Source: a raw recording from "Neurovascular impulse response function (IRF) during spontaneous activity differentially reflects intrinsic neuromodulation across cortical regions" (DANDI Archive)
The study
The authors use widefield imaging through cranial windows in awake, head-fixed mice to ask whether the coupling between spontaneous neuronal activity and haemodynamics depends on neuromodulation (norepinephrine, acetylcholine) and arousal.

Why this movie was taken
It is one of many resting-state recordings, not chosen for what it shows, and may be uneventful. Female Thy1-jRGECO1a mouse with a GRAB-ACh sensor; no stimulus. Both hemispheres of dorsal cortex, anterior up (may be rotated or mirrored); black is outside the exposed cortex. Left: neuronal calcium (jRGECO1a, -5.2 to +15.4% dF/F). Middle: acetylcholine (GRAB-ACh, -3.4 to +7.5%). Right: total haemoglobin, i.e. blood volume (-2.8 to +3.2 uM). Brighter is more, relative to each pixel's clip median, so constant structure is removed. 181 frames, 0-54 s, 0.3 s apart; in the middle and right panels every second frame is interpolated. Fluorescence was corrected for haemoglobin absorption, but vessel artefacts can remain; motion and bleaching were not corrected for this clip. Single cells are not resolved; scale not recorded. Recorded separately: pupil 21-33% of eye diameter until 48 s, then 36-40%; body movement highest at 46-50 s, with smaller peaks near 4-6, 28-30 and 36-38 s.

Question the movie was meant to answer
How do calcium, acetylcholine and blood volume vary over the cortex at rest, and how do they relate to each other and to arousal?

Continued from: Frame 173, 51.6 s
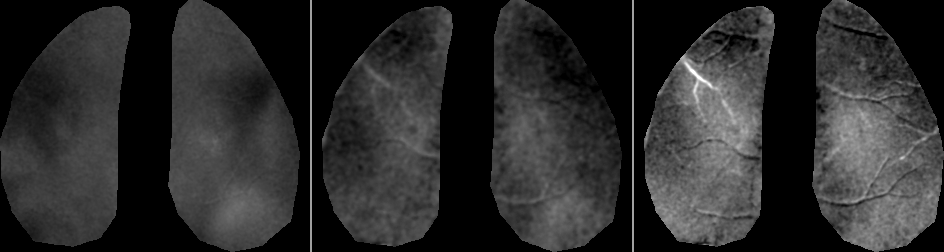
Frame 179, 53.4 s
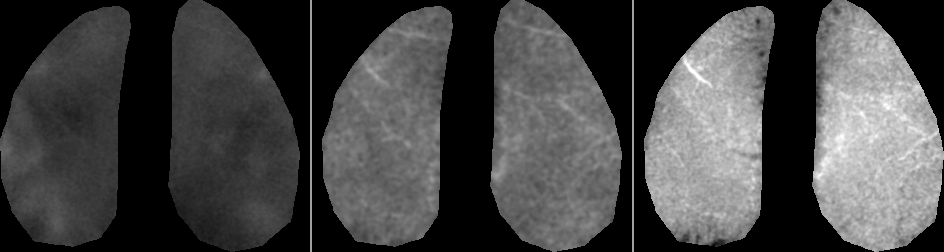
Blood volume now rises across nearly the whole exposed cortex, replacing the regional pattern left by the central volleys. Frontal cortex, which emptied from about 50 s, fills from 52.5 to 53.4 s along with the rest, though least. Central pyramidal areas fire a strong bilateral volley at 52.5 s, with anterolateral spots, and fall silent by 53.1 s. The vascular rise begins with that volley, within the blur of interpolation, and spreads far beyond it, so a local response is unlikely to explain most of it; central cortex does rise highest, to 1.5-2.0 uM at 53.4 s, and a local response may add there. Arousal-linked dilation, with the pupil still enlarged, or a global vascular oscillation is plausible, though a gain of over 1 uM within 0.6 s is abrupt and motion may add to it.

The posterior calcium focus disappears by 51.9 s; only weak lateral and posterior foci remain at 53.4 s.

Acetylcholine reaches a frontal trough at 52.2 s, pulses in medial frontal cortex of one hemisphere at 52.8 s, just after the central volley, then evens out above its trough, probably after renewed basal forebrain firing. Its even rise parallels blood volume and its vessels turn from dark to bright, so haemoglobin contamination or motion may contribute.

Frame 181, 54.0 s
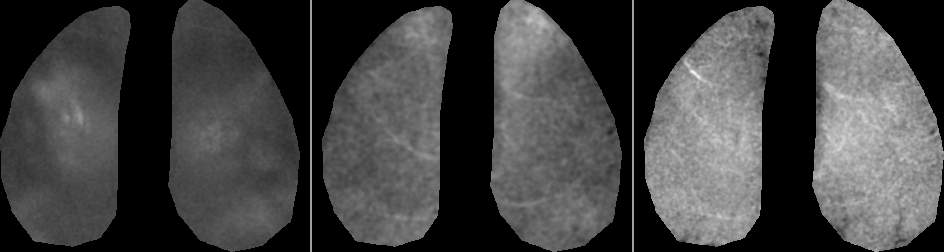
Central sensorimotor cortex ends the recording with another bilateral volley, and a frontal acetylcholine pulse begins as the cortex-wide rise in blood volume subsides. At 53.7 s the paired pyramidal areas, probably limb cortex, switch on within 0.3 s over a weaker rise across most cortex, suggesting shared thalamic or callosal drive plus a broader increase in excitability. By 54.0 s they are fading, while anterolateral cortex in one hemisphere stays active and forms an oblique band with the central focus.

Acetylcholine rises in medial frontal cortex of both hemispheres, about one and a half times as much in one, the same side as in earlier pulses, probably through renewed basal forebrain firing with the pupil still enlarged. Like many earlier pulses it accompanies a central volley. Frontal pyramidal activity rises only briefly at 53.7 s and is back at median as acetylcholine climbs, and blood volume there falls, so haemoglobin contamination is an unlikely explanation.

Blood volume declines over most cortex, most clearly frontally, and the lateral pial branches fade. This fits a waning global dilation or oscillation; any vascular response to the new volley would come after the recording ends.

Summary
Pyramidal neurons (calcium), basal forebrain axons (acetylcholine) and vessels (blood volume) vary on partly shared schedules in this awake mouse. Pyramidal activity comes as brief, mostly bilateral foci in lateral, anterolateral and central sensorimotor cortex, probably through shared thalamic or callosal drive. Central volleys recur (including 9.0, 13.5, 17.7, 24.3, 26.1-26.7, 36.9-37.8, 42.0 s), with quiet phases between (17.1 s, deepest at 39.3 s).

Acetylcholine rises more widely, often peaking in medial frontal cortex, and many of its pulses accompany central volleys (13.8, 24.6, 26.4, 37.8, 46.2 s). Pulses are largest with movement (37.2-37.8, 46-50 s); others arise without a listed movement peak (13.8, 16.2, 33.6 s). It falls to a deep frontal trough at 42.0 s.

Blood volume combines broad, abrupt swings, lowest at 28.2 s, with local rises about one second after firing, as in anterolateral cortex (22.5-23.4, 36.0-36.9 s). When movement peaks, central firing becomes sustained (47.1-50.4 s), pial branches fill (48.6 s) and a bilateral central rise peaks near 49.8 s. Blood volume then rises almost everywhere (53.4 s), with the pupil enlarged, and declines by 54.0 s as acetylcholine pulses frontally again.

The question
This movie answers partly. Calcium is regional and bilateral; acetylcholine is broader and often frontal. The two are linked: before the final movement bout, medial frontal acetylcholine correlates with central calcium (about 0.65) better than with medial frontal calcium (about 0.3). Optical crosstalk of 3-9% (PMC11177117) is too small to explain the frontal pulses. The link is not obligatory: the 42.0 and 43.8 s volleys come at low acetylcholine, and the 16.2 and 33.6 s pulses lack a volley. Frontal acetylcholine follows body movement fairly closely in 2 s averages (about 0.8; 0.7 before the bout) and the pupil less (about 0.6-0.7), as cholinergic axons track arousal in other work (PMC10238096).

Local neurovascular coupling is best supported at 22-24, 36-37 and 49-50 s. Brief central volleys leave at most a rise of about 0.1 uM above the rest of cortex, visible only when they are averaged. Broad blood volume swings do not reliably follow acetylcholine: the rises at 31.8 and 40.5 s are no larger than ordinary fluctuation, and before the final bout blood volume is, if anything, lower one to two seconds after an acetylcholine pulse. The rises at 49-50 and 53.4 s with the enlarged pupil allow an arousal component, like the pupil-linked global signal reported elsewhere (PMC4922613). Cause is not shown: norepinephrine was not measured, few events occurred, and motion and haemoglobin contamination affect both signals.

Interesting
1. Central cortex shows a large blood volume rise only after sustained firing (48.6-49.8 s). Its integrated calcium was more than ten times that of a typical brief volley, and its local rise exceeded theirs by a similar factor, so vessels may simply sum activity over time; arousal gating remains possible. Confidence is moderate to low, as firing and movement coincided and the display clipped. Test: vary optogenetic stimulus duration at matched pupil size, with and without cholinergic or noradrenergic blockade.

2. Medial frontal acetylcholine pulses are consistently stronger in one hemisphere (18.0, 48.6, 54.0 s). The same side leads, by about 1.4-1.5 times over frontal cortex, in two other recordings of this mouse and one of another mouse, without a matching asymmetry in calcium or blood volume. This favours a fixed cause such as uneven sensor expression or optics over momentary lateralised release. Confidence is high in the asymmetry, moderate in this reading. Test: an acetylcholine-insensitive sensor and bilateral recordings of cholinergic axons.

3. Central and neighbouring pyramidal populations sometimes oppose each other: anterolateral patches are quiet during the 42.0 s volley, and a band joining both falls silent at 43.2 s while lateral cortex fires. Over the recording these areas mostly rise and fall together, and opposition, stronger with lateral than anterolateral cortex, appears only once the shared signal is removed, which itself favours negative values. Lateral inhibition or alternating thalamic drive could do this. Confidence is moderate for single events, low as a rule. Test: measure lagged correlations over longer recordings, then silence interneurons or thalamic nuclei.

